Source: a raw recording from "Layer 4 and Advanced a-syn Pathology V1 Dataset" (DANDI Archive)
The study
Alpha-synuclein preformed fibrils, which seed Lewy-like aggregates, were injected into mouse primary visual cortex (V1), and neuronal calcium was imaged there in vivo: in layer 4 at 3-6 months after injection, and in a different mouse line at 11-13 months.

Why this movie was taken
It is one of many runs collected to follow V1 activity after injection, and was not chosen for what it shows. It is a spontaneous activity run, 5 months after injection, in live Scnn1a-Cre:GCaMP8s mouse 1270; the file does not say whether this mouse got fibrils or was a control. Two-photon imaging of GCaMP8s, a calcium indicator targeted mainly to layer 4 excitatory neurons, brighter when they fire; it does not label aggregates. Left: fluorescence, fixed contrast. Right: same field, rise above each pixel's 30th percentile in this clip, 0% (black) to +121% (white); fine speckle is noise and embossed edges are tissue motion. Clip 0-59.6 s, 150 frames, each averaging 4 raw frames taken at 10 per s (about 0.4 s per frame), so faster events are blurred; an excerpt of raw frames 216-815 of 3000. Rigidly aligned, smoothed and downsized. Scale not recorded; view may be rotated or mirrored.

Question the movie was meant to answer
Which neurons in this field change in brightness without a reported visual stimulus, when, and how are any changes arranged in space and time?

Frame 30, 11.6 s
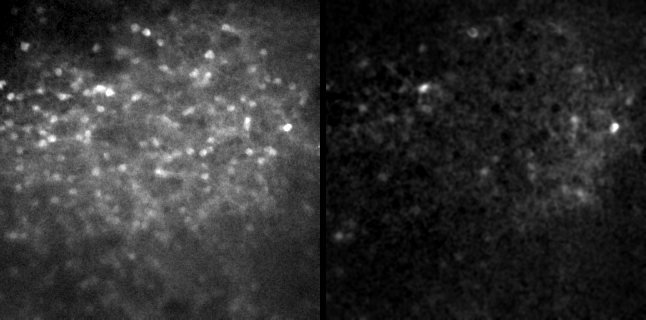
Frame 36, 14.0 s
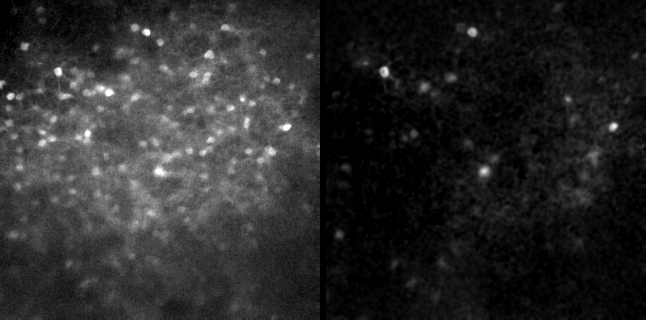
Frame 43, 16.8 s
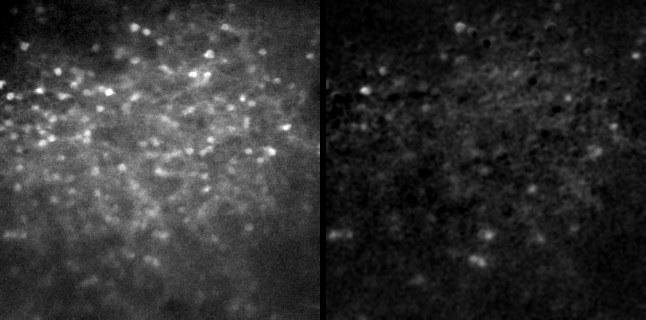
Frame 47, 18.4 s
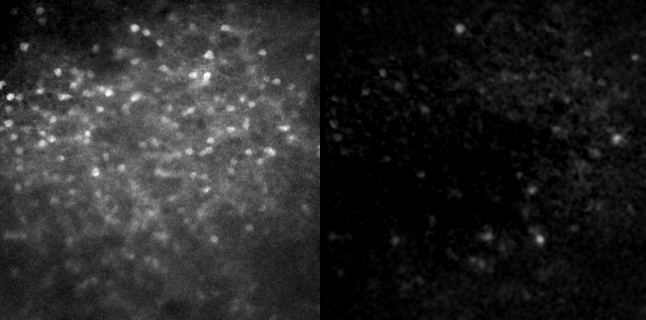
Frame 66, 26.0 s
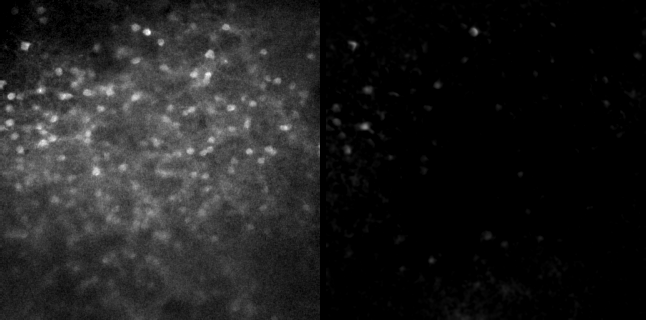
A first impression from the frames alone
A spatially distributed set of about ten neurons seems to be reinstated 30 s later, with a partly similar order. Seen: somata raised at 13.6-15.2 s reappear at matching positions at 44.0-49.2 s. They are the far-edge neuron with haze below it, the central neuron with the same two companions, one member of the pair below the dim zone plus the cell just beyond it, a small adjoining pair between edge and centre, then the upper dim-zone-border neuron and a far-side neuron. In both bouts the far-edge neuron is on early (about 10.8 s and 40.0 s). The border and far-side neurons come late (14.0-14.8 s; both present at 47.6 s). The second bout is stretched and also recruits other cells, such as the near-edge and lower-field neurons, and a cell beside the dim zone from the first bout is not clearly back. The notes recorded only two of these cells as recurring. Known: spontaneous cortical activity can re-express coactive ensembles. Inference: this may be reactivation of one ensemble rather than independent recruitment. The cells were matched by eye across two episodes, so chance overlap among often-active cells is a real alternative.

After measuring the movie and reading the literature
Some visual cortex neurons fire together again later
In one minute of spontaneous activity in one mouse's visual cortex, ten of ten re-examined neurons that lit up at 11-16 seconds lit up again at 40-49 seconds, but their firing order was not reliably repeated and the population match was no greater than ordinary correlated activity would give.

Cells in visual cortex fire without a stimulus, and groups of them tend to fire together more than once. The first reader saw about ten neurons light up at 11-16 s and again at 40-49 s, and suggested one ensemble reinstated in a similar order.

What could not be tested comes first: behaviour, screen content and treatment are not recorded, the same cells cannot be found in other movies, and only 600 of 3000 raw frames, averaged in fours, are available. Two tests went against the reading. Order is not reliably repeated: p=0.25 for 21 shared cells, 0.17 for ten named cells, 0.19 for a stretched template. And when surrogates keep the correlations among cells, the best match is no larger than expected (p=0.55-0.58).

The recurrence itself is real. All 11 usable traces at named positions rise in both episodes, for example 0.81 and 0.83 dF/F for the far-edge cell; the upper cell does not clearly return. In 167 active somata, chosen without regard to the claim, the episodes are more alike (r=0.26) than independently shifted cells allow (p=0.0005), also without the named cells. A blind scan of 5.2 s windows picks 13.2 and 45.2 s, also without the 35 ROIs at the display ceiling. Shuffling identity among neighbouring cells destroys the match. The match is graded: 21 shared cells against 15-17 expected, and no cell exceeds z=1.5 in both.

Could processing have made it? Averaging blurs order but cannot create cell-specific transients. Right-panel scaling was avoided by using linearised fluorescence. The excerpt limits us to two events. Neuropil correction matters: without it the pair falls to 0.116, not significant against block maxima (p=0.08), and 2.0 and 3.6 s windows favour other pairs. Focus change is unlikely as main cause, since shifts are sub-pixel and onsets staggered, but the fine background is somewhat similar and bout 2 resembles the motion signature (r=0.63), so a small contribution remains possible.

Five of five other movies have a distant window pair of comparable similarity, and none of six exceeds correlation-preserving surrogates at p<0.05. The inference is ordinary correlated activity; its drive is untested. The nearest paper opened, PMC8376248, established recurring spontaneous ensembles in V1 layer 2/3; PMC8643497 measured synchrony after fibrils in somatosensory cortex. Nothing beyond the layer and the preparation is left as new.

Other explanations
1. Independent chance overlap among often-active cells: rejected at population level, about 5%. The raw count alone, 21 shared against 15-17, is only weakly above chance.

2. One discrete ensemble with a repeated, stretched order: about 7%. Against: 21 shared cells give rho 0.26, p=0.25; 10 named cells p=0.17; template match not above identity-permuted cells, p=0.19. For: forward match 0.387 exceeds reverse 0.072. Sensitivity: an implanted copy scores 0.85-0.96 (p=0.016, the smallest value possible with 60 permutations), and a simulated 1.75-fold stretched order in 21 cells is detected with 92% power at 2 s jitter but only 41% at 4 s. A loose order is therefore not excluded.

3. Shared focal shift, motion or haze: about 8% as main cause. Against: in-plane shifts at most 0.5 px; structural correlation 0.944 and 0.933 against 0.944 overall with SD 0.009; onsets staggered over seconds; smooth haze not similar (69th percentile); partial correlation after removing a motion signature 0.21. For: structural correlation is about 1 SD low in bout 2; the bout 2 vector itself correlates 0.63 with that signature; fine background outside active cells is similar (r=0.196, 98th percentile). Without neuropil correction the pair falls to 0.116 (91st percentile, best pair at 8.0 and 27.6 s) and is not significant by 64 px block maximum (p=0.08), though still above per-cell shifts (p=0.003).

4. Repeated arousal, locomotion or visual input: compatible with the best explanation, not separable here.

5. Fibril effect: cannot be tested, treatment not recorded.

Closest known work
PMC8376248 (passages opened), Long-term stability of cortical ensembles: the nearest. Same: two-photon spontaneous activity in mouse V1; co-active groups recurring within a session more than in shuffled data, with incomplete membership and in some cases a locomotion correlation. Differs: layer 2/3, GCaMP6, weeks of recording, no fibrils, no ordered replay claimed in the passages read. What is left as new: only that one minute of a layer 4-targeted line in a fibril study shows the same kind of thing.

PMC8643497 (passages opened), fibril mice: two-photon at 10 Hz; raised synchrony during whisking but not at rest. Differs: layer 2/3 of somatosensory cortex, striatal injection, pairwise correlations, known controls.

PMC12160389 (abstract opening only): stereotyped spontaneous dynamics in ferret visual cortex before eye opening, wide-field.

PMC3689151 (abstract opening only): repeated spike sequences, hippocampal CA3 ex vivo, millisecond scale.

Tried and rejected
- A first maximum-statistic test gave p=0.72; rejected because circular shifting makes the clip's two ends adjacent. Restricting lags to 15.2-44.8 s gave p=0.002.
- A third recurrence at 56-58 s: some members rise, but the pattern as a whole does not match bout 1 (r=-0.02).
- Counting cells with z>1.5 in both bouts: 0 against 0.96 expected, so the match is graded, not carried by the strongest cells; z>1: 8 against 4.7; z>0.5: 24 against 15.5.
- Field matching to other movies of this mouse failed.
- Without neuropil correction, or with weak ROIs (threshold 0.15), the best pair is about 8 and 27 s.
- Not possible here: 10 Hz order, the other 2400 raw frames, behaviour, treatment, the same cells under visual stimulation.

